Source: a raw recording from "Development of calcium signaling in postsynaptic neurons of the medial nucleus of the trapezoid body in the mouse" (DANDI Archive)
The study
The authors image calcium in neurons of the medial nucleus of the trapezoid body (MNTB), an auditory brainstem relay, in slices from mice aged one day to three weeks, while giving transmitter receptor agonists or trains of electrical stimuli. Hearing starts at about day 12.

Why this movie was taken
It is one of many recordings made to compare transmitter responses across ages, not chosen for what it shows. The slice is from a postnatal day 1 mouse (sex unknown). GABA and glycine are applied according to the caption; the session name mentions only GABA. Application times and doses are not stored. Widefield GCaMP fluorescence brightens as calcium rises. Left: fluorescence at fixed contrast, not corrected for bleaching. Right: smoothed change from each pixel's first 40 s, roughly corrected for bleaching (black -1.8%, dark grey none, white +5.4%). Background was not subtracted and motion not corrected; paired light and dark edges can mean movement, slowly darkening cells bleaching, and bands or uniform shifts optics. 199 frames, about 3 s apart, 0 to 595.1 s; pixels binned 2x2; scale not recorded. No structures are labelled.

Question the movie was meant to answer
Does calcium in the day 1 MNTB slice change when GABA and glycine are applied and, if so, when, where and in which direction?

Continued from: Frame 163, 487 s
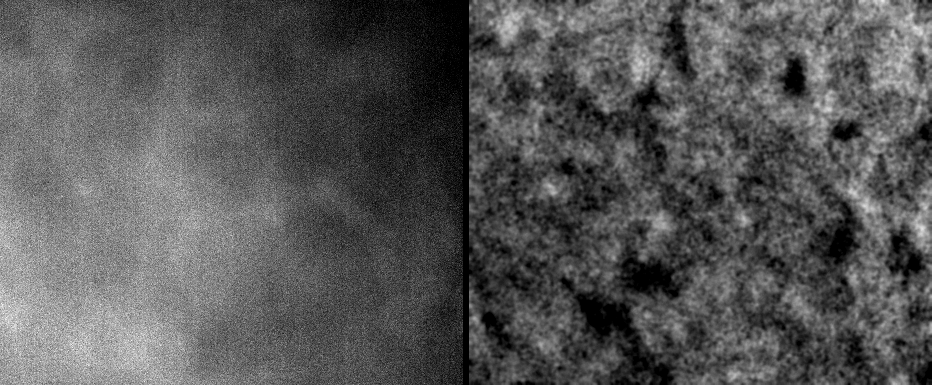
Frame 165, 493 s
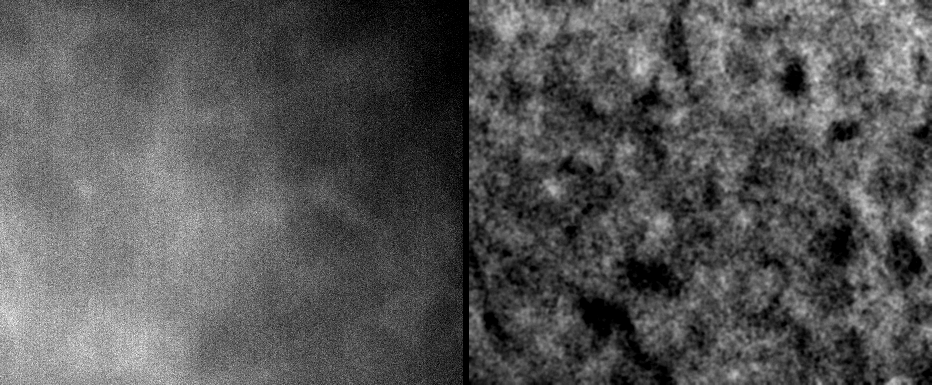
The MNTB neurons still show no calcium response that can be assigned to GABA or glycine, and the slice at 493 s is essentially as it was at 487 s. At 490 s signal is lost along two opposite edges, cutting across tissue and one of the soma-sized dark profiles alike, as in the earlier banded frames. Chloride-driven inhibition would not follow such borders, so this loss is optical, and the profile is back at its usual depth one frame later.

The pale streak on the fold's far limb is slightly softer at 493 s, and the dark patch beside it no longer has the crisper edge I noted at 487 s, so that sharpening was probably focus flicker rather than a lasting shift. The small profile within the labelled tissue neither builds nor fades, and the dark profiles show no recovery. This steadiness argues against a new, strong drug effect over these seconds, but not against a weak or already standing one.

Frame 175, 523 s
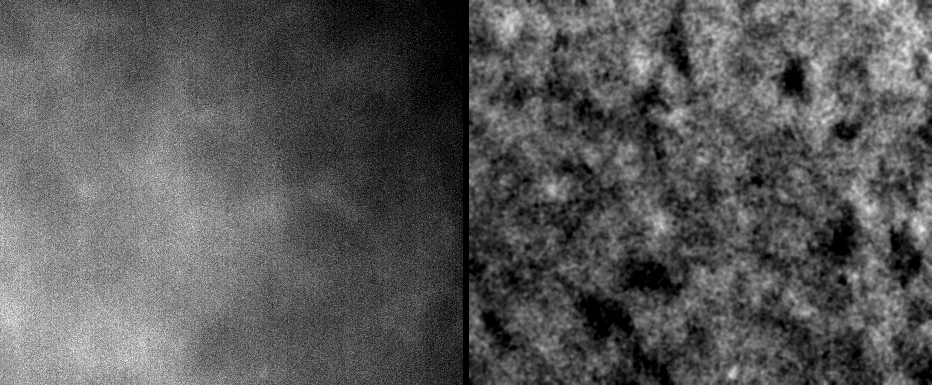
The MNTB neurons still show no calcium response that can be assigned to GABA or glycine, and the slice is essentially unchanged over these 30 s. The larger soma-sized dark profile near the dim margin stays equally deep and in place. The smaller dark patch nearby looks paler at 523 s, but it was still dark at 517 s, so one frame cannot be read as a cell regaining calcium after drug washout.

A thin dark line along the fold shows faintly from 514 s with no soma attached, which fits a small focus or position change better than a process losing calcium. The small profile within the labelled tissue only flickers. The triangular, soma-like profile near the dim margin has gained a clearer outline, with brighter edges rather than a brighter interior, so it is probably a cell coming into focus rather than filling with calcium.

A fresh, strong depolarization should have lifted several somata together, and none rises. These seconds therefore add evidence against a large new response, but cannot show whether the drugs were present, already washed out, or acting too weakly to resolve in blurred tissue.

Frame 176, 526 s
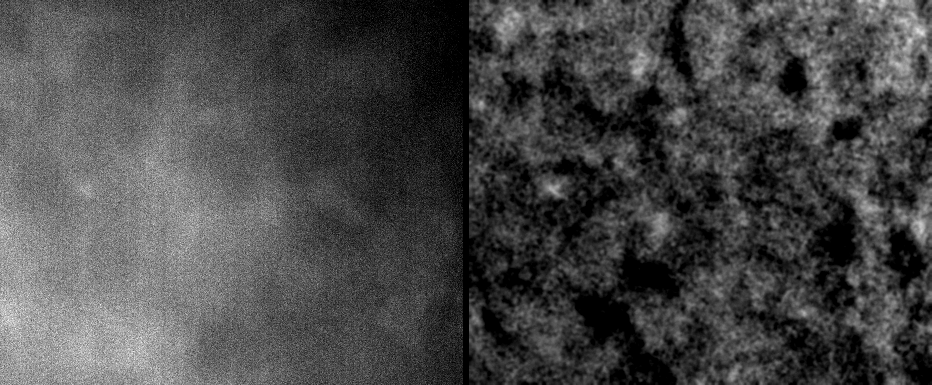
The MNTB neurons show no calcium response that can be assigned to GABA or glycine in this 3 s step. GCaMP signal falls modestly across bright tissue and poorly labelled margin together, as in the earlier lamp-like dips. Chloride-driven inhibition should differ between somata, neuropil and weakly labelled tissue, so an optical cause remains likelier, though a small neuronal component could be hidden within it.

The two soma-sized profiles near the dim margin look larger and more solid at 526 s, but they keep their places. A field-wide fall would push their already low borders below the map's black limit, so this does not show new calcium loss in those cells. The smaller one, paler at 523 s, looks fully dark again, yet its level relative to its surroundings is unchanged, so neither the paling nor the darkening marks a cell changing its calcium. The small profile within the labelled tissue stands out slightly more against its darker surroundings, without a convincing rise of its own.

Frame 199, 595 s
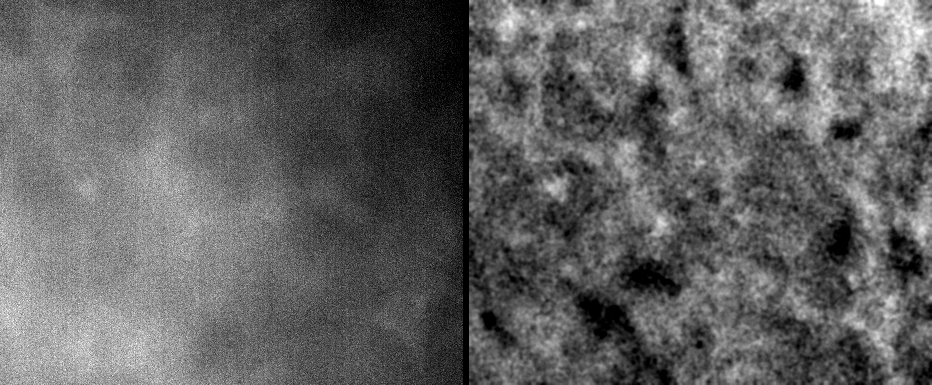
The MNTB neurons reach the end of the recording without a calcium response that can be assigned to individual cells. GCaMP signal recovers from the 526 s dip, drops briefly once more at 553 s, and ends about 0.8% above reference at 595 s. This last rise, mainly from 583 s, is largest in the central labelled tissue, which gains about twice as much as the field as a whole. The uncorrected fluorescence shows it too, so bleaching correction is not the cause. A late calcium rise in blurred neurons is possible, but without resolved somata a change in tissue depth is as likely.

The triangular, soma-like profile near the dim margin ends with a crisp outline and a darker interior, which supports focus moving through the slice. The two dark profiles near that margin shrink at their borders as the whole map lightens, but their cores remain, so this is not recovery after washout.

Across the movie, the clearest candidate for a drug effect is the whole-slice brightening that built up from 138 s, held from 174 to 261 s and had gone by about 330 s. It has a direction, upward, but no cellular location, so it does not prove a calcium response or reveal the chloride gradient at day 1.

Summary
MNTB neurons at postnatal day 1 probably hold high internal chloride; in this nucleus the switch to hyperpolarizing inhibition is reported to finish only about P12 [PMC10709408]. GABA or glycine would then depolarize the cells and perhaps open calcium channels. In this movie no resolved soma flashed. The main event was slow and shared: after a dip at 135-147 s, GCaMP signal climbed across the whole slice, stepped up at 174 s, stayed about 2% above reference until 261 s, and fell back to about 0.5% by 330-343 s. It is present in the uncorrected fluorescence, so it is not a bleaching artefact. Brief dips (33, 165, 267, 301, 355, 391, 469 and 526 s) scaled with local brightness and are best read as lamp or detector flicker; edge bands (such as 63, 135, 379, 433 and 490 s) are optical. The plateau did not scale that way: the brightest tissue gained least, and the central labelled tissue rose most by 261 s. The slice also crept slowly and lost sharpness after about 264 s, without abrupt jumps, and several soma-like profiles faded for good.

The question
Possibly yes, upward, from about 140-174 s until 261 s, but this is not established. For a calcium response: other day 1 recordings from the series follow a similar schedule. In one from another animal (16244100), single somata brightened by about 4-6% relative to their surroundings, one from about 135 s and another from about 160 s; two more (16244094, 16244099) brightened field-wide at about 140-250 s and declined from about 260 s. Against: here no soma led, dark ovals and the dim margin rose too, a slow climb had begun before 40 s, and focus, bath level or illumination could change when solutions are switched. Application times are not stored. A soma response as large as that in 16244100 is not seen in resolved profiles here; weaker or blurred responses, in either direction, could be hidden.

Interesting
First, the shared plateau may be calcium summed from many blurred neurons and neuropil (low to moderate confidence). Test it with logged application times, vehicle-only solution switches, gabazine plus strychnine, and a calcium-independent marker.

Second, one soma-like profile near the dim margin lost about a quarter of its contrast within 9 s, at 132-141 s, the largest quick local change in the movie, just as the slice dimmed and before it brightened. It then held, lost more from about 225 s and never recovered; a rounder neighbour faded slowly from about 219 s. Lowered resting calcium by inhibition is possible for the quick step, since in 16244100 one soma dimmed at about 140 s and recovered near 280 s. Here defocus is likelier, because nothing recovered. Ratiometric imaging would separate them.

Third, the tissue moved in depth (fairly confident). A small profile within the labelled tissue emerged gradually, already faint by 243 s and about 10% above its surroundings by 460 s, while the original bright body faded and slid toward the field edge, and a triangular soma-like outline sharpened late. Swelling involving chloride and water entry is only a guess; bath flow or slow settling is simpler. Track fiducial beads with and without drugs.

